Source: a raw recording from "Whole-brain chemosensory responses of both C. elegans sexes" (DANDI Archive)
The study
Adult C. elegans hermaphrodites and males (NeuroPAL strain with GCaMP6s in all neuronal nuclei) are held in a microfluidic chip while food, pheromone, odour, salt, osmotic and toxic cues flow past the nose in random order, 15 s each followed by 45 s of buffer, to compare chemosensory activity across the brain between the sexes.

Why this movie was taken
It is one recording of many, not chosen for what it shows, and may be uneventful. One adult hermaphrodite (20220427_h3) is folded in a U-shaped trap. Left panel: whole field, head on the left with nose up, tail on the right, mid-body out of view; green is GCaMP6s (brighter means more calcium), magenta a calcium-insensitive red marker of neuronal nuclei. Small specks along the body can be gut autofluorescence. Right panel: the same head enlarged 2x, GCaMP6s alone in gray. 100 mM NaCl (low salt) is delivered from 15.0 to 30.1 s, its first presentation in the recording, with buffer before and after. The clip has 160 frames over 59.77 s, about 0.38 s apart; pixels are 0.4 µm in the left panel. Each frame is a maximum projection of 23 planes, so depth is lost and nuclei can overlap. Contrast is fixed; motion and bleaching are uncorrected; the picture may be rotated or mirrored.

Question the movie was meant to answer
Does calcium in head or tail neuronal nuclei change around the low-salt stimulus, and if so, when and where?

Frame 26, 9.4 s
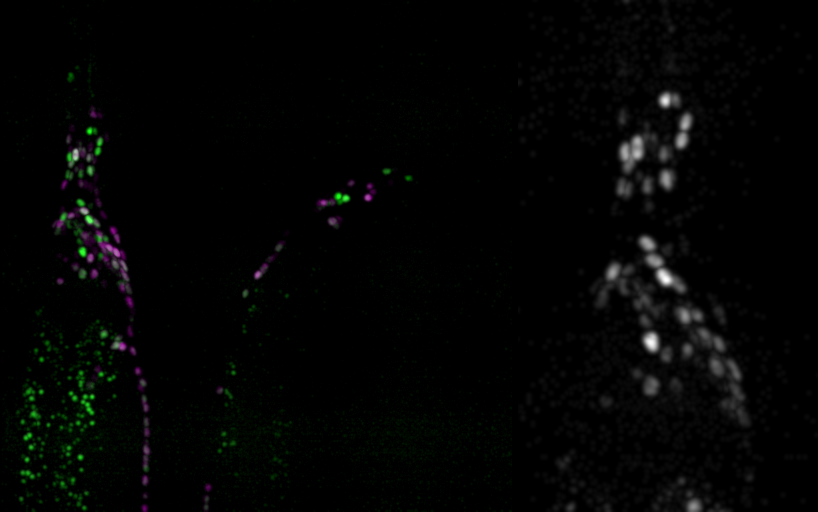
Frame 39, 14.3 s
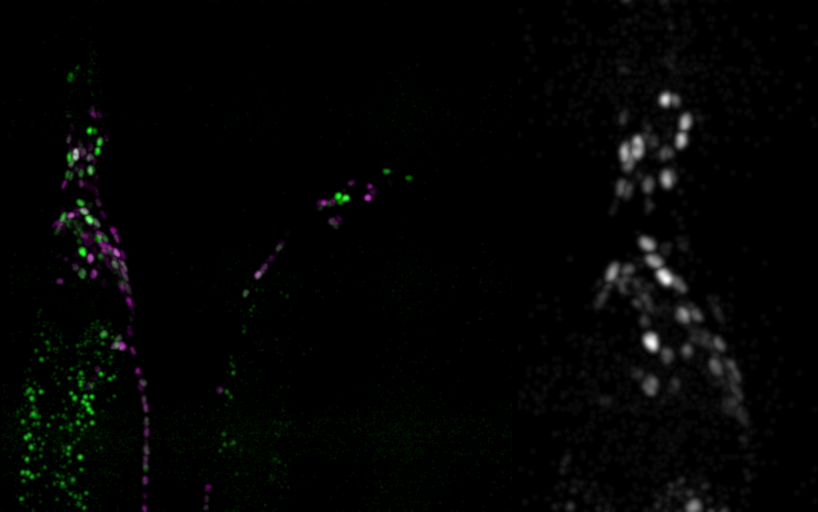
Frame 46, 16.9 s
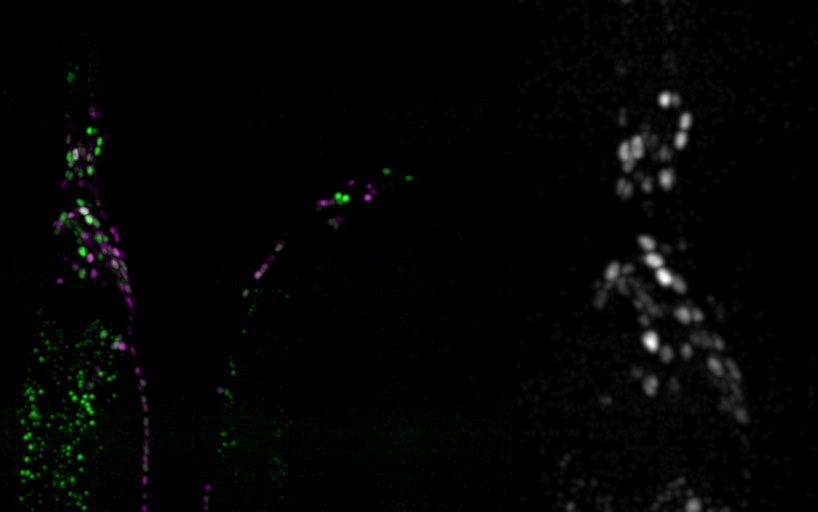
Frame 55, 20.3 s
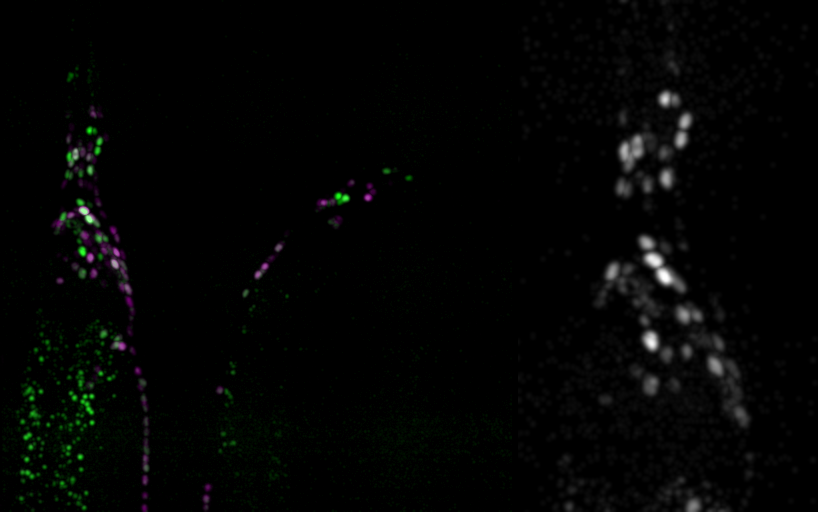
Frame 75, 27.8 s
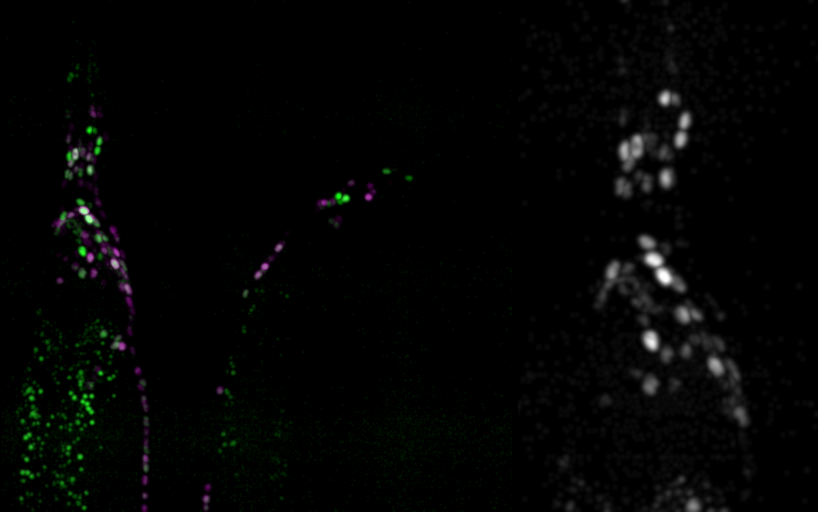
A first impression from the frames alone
One lateral-ganglion neuron reverses a slow decline under a second after the salt switch and doubles while its touching neighbours hold. Seen: this nucleus is weaker than or level with its anterior neighbour at 14.3-15.0 s, clearly brighter by 16.9 s and nearly equal to its posterior neighbour by about 20 s. From the notes: onset is about 15.8 s, the level roughly doubles, the posterior neighbour changes by under 10%, and the red marker rises too. Inference: the timing fits a salt ON cell such as ASEL or an early command neuron such as AVA. The cell was at its minimum when salt arrived, so a rebound that happened to coincide with the switch remains possible. The notes report no such doubling in two other hermaphrodites, so any response may depend on state.

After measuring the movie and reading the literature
A salt-timed flash is a wider network switch
A nerve cell that doubles its calcium signal as salt is switched on does so along with other nerve cells from head to tail, in what looks like the worm's ordinary backing-up command switching on; whether the salt, the flow switch or chance set the moment cannot be told from one event.

The cause of this event cannot be settled here: there is one salt pulse in this worm, no NeuroPAL identity and no depth. What is seen is clear. The middle of three nuclei behind the nerve ring fades for 15 s, then its GCaMP signal rises 2.25-fold, turning at 15.2-15.7 s depending on channel and region. The anterior neighbour holds; the posterior one is clipped, so only 1 of 2 neighbours tests the claim.

It is not one neuron acting alone. Without hand-picking, 9 of 112 nuclei follow it and 15 oppose it beyond their own circular-shift maximum. Five picked partners in the ventral head and posterior body rise 1.9- to 3.1-fold. The target was already active at 0 s and stays high to about 52.5 s, long after salt; 4 of 5 partners end at 53-54 s, one has fallen by about 40 s. This resembles the reversal command state, AVA or a partner with A-type motor neurons. That is inference.

Was salt the trigger? The evidence is divided. For a trigger, the target and 3 of 5 partners turn within about half a second of the valve, which also shifts the head slightly. Against a specific salt effect, 0 of 2 other salt worms show a comparable rise, and the copper worm's position-matched nucleus rose 1.2 s before its valve. Slope changes in this clip spread over 13-19 s and are as frequent at 53 s, without any cue, as at the valve (13 against 10). Some opposing nuclei fell from 9-11 s, but the rising ones did not start early, and several opposing ones merely declined from the start. I favour a spontaneous switch at a chance time (45%), with flow (25%) and salt (20%) both open.

A caution: the marker called calcium-insensitive tracks green in 101 of 145 strongly changing objects over six movies, though in only 6 of 14 in one of them. Why is untested, so green/red ratios should be checked. Max projection could hide an overlapping nucleus, but hardly opposite changes in separate ones.

The nearest opened paper, PMC13661047, already reports long AVA activity weakly tied to stimuli in chip-held worms; PMC6624016 describes abrupt coordinated switches. PMC6333676 links a salt increase to AIB inhibition. The source paper was not found. What remains is one more example. The deciding test is every cue and buffer pulse of this worm, with identities, sorted by the network's prior state.

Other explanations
1. Flow or pressure step at the valve triggers or completes the switch: about 25%. For: 4 of 6 rising nuclei turn within 0.5 s of the valve, which moves the head slightly. Against: the copper switch began 1.2 s before its valve; only 1 buffer control.
2. Salt-evoked command transition: about 20%. For: onset within 0.7 s of the recorded valve time and slow decline from about 29.9 s (29.0-30.8). Against: 0 of 2 other salt worms; no clear leading sensory ON cell here, though a dim one could be missed; salt may reach the nose late, since the cleanest ON cells start at 17.9 s (salt) and 18.6 s (food), only 2 cells that could simply be slow.
3. Salt ON sensory cell such as ASEL: about 5%. Against: activity before the cue, high until about 52 s, locked to posterior nuclei.
4. Motion, defocus or overlap in the projection: about 5%. For: red rises too, and depth is lost. Against: drift under 0.8 px, separated nuclei with opposite signs.
Spontaneous switch at a chance time: about 45%. These sum to 100%.
The red marker is not a clean motion control: with clipped nuclei removed in both channels, red tracks green (r>0.7) in 101 of 145 nuclei or gut granules changing over 50% (16/26, 13/19, 6/14, 25/32, 15/19, 26/35 per movie). That exceeds half in 5 of 6 movies; the cause (crosstalk, channel labelling, granules, motion in jolted clips) is untested.

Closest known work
Nearest: PMC13661047 (opened at passages). Same: chip-held worms given pulses, AVA and an anticorrelated partner with prolonged time courses 'weakly correlated with stimulus onset', with buffer-only traces. Differs: food, head only. Left as new: only a single salt-pulse example that includes posterior nuclei, of uncertain identity; no new principle.
PMC6624016 (opened at passages): abrupt coordinated transitions and AVA bouts in immobilized worms (data of Kato et al. 2015). No salt pulses.
PMC6333676 (opened at passages): a salt increase inhibits AIB through ASEL. Differs: AIB, not AVA; a rise here is not what it would predict.
PMC5780044 and PMC8439659: abstracts only, not opened; AVA and A-class motor neurons in backward movement.

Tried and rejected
Single-cell response: rejected (24 of 112 nuclei co-vary). Drift and repeated frames: rejected. Red as motion control: not usable. Early red scaling used a maximum code of 255; the true maximum is 165, so red clipping was missed in a check and its 60-100% tracking figure is withdrawn for a check's 101 of 145. Red onsets quoted are from a check, except (145,407), from a check. My earlier statement that the whole switch was 'already under way' before the valve is narrowed: it holds for some falling nuclei, not for the rising ones. A population-speed detector missed the visible event and is not used. Boxcar hits ending at 32.3 s in other2 and other6 are the movement near 32.7 s. The boxcar search did find clear ON cells in other3 and other6, as a positive control; both sit at about (72,230), unexplained. The copper match is by position, by eye.

